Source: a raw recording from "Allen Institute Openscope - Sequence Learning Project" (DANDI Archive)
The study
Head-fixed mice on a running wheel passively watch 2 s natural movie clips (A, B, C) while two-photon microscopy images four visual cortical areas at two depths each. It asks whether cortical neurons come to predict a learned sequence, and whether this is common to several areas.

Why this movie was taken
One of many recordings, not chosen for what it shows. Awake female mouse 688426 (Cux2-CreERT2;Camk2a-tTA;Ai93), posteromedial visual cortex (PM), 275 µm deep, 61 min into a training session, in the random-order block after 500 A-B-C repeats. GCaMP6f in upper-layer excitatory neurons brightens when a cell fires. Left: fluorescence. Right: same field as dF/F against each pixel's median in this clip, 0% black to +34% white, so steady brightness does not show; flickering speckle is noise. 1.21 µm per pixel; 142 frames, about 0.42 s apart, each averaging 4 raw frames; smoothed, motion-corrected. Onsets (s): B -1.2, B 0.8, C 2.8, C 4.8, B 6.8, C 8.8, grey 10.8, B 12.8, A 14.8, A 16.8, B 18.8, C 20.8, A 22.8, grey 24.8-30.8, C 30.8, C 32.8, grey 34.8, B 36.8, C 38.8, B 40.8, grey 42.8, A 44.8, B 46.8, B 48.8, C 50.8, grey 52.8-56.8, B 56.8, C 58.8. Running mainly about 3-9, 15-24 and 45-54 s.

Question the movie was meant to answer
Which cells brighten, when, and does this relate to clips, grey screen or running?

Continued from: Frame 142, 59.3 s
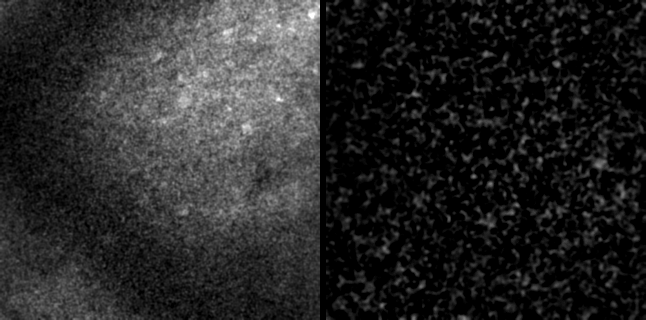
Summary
PM's upper-layer excitatory neurons fire sparsely and in turn; calcium entering with spikes brightens GCaMP6f, and clearance dims it within about a second unless firing continues. An adjacent pair and a larger cell are active at 0.0 s and then fall silent. During the first, slow run other cells take over: one near the edge (2.9-4.2 s), an elongated source beyond the dim band (2.9-6.3 s), and strong bursts at 7.6-10.5 s. The field is quiet from 10.9 to 16.4 s, active in the second run from 16.8 s, with four sources at 21.0 s, yet nearly silent at 21.9-23.6 s while running continues. One neuron fires from 24.0 s, late in A, through 27.8 s in grey, and again in C (31.6 s). Apart from weaker signals, 33-37 s is quiet. Single-cell bursts at 37.9-45.9 s and turnover during the last run (46.7-53.0 s) end in quiet. Several neurons recur: one of the opening pair at 20.6-21.5 and 37.9-39.5 s, and an edge-cut neuron six times. Steady cells vary little beyond noise, so focus shifts are a minor concern except near 5.5 s.

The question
The movie answers partly. It shows clearly that individual neurons brighten, mostly one to four at a time (16.8, 21.0, 24.4, 37.9, 51.3 s). It shows no reliable link to a clip. The best candidates are the pair neuron, active late in three of ten Bs, and a main-tissue cell raised in about three of eight Cs (5.5, 9.7 and 21.0-21.5 s) but also in grey at 26.9 s. With some 27 sources compared, such matches are expected by chance. The burst in C at 31.6 s is not repeated at 33.2-34.1 s. Grey does not silence the population (25.7, 26.9 and 43.8 s). Running goes with more activity, about 1.4 strong sources per frame against 0.6 at rest, but the slowest bout is the busiest, and silence at 21.9-23.6 s and bursts at rest (24.8-32.4 and 37.9-44.2 s) show it is neither sufficient nor necessary. In other PM recordings running lowers average activity during visual stimuli [PMC8967903], so three bouts prove little. Weak tuning and learned prediction cannot be tested.

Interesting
1. One neuron stays active for about 4 s, from 24.0 to 27.8 s, across A and grey, creeps up again late in grey and bursts in C at 31.6 s. This could reflect recurrent drive or a slow change in excitability. I am fairly confident of the lasting activity, but not of the cause. Long grey recordings with pupil tracking, or patch recording from such cells, would test it.

2. An edge-cut neuron fires at 6.7, 16.8, 32.4 and 40.4 s, each about 1.6-2 s after a clip began, which could suggest elapsed time or an expected transition. But it also fires at 43.8 s, 1 s into grey, and at 45.0 s, as A begins, so intrinsic or recurrent bursting is the simpler reading. Confidence in a timing signal is low. Shifting the field and varying clip duration over many trials would test it.

3. A thin source beyond the dim band is raised at 2.9-3.8 and 5.0-6.3 s, with processes leaving both ends at 3.4 s and no clear soma. It could be local dendritic calcium, or dendrites of a neuron firing outside this plane. In another recording from this mouse a day later, tissue in a similar position lights up as a branching, dendrite-like figure. Confidence is moderate that it is a process, low that the signal is local. Fast multi-plane imaging with sparse labelling would separate these and exclude depth shifts.

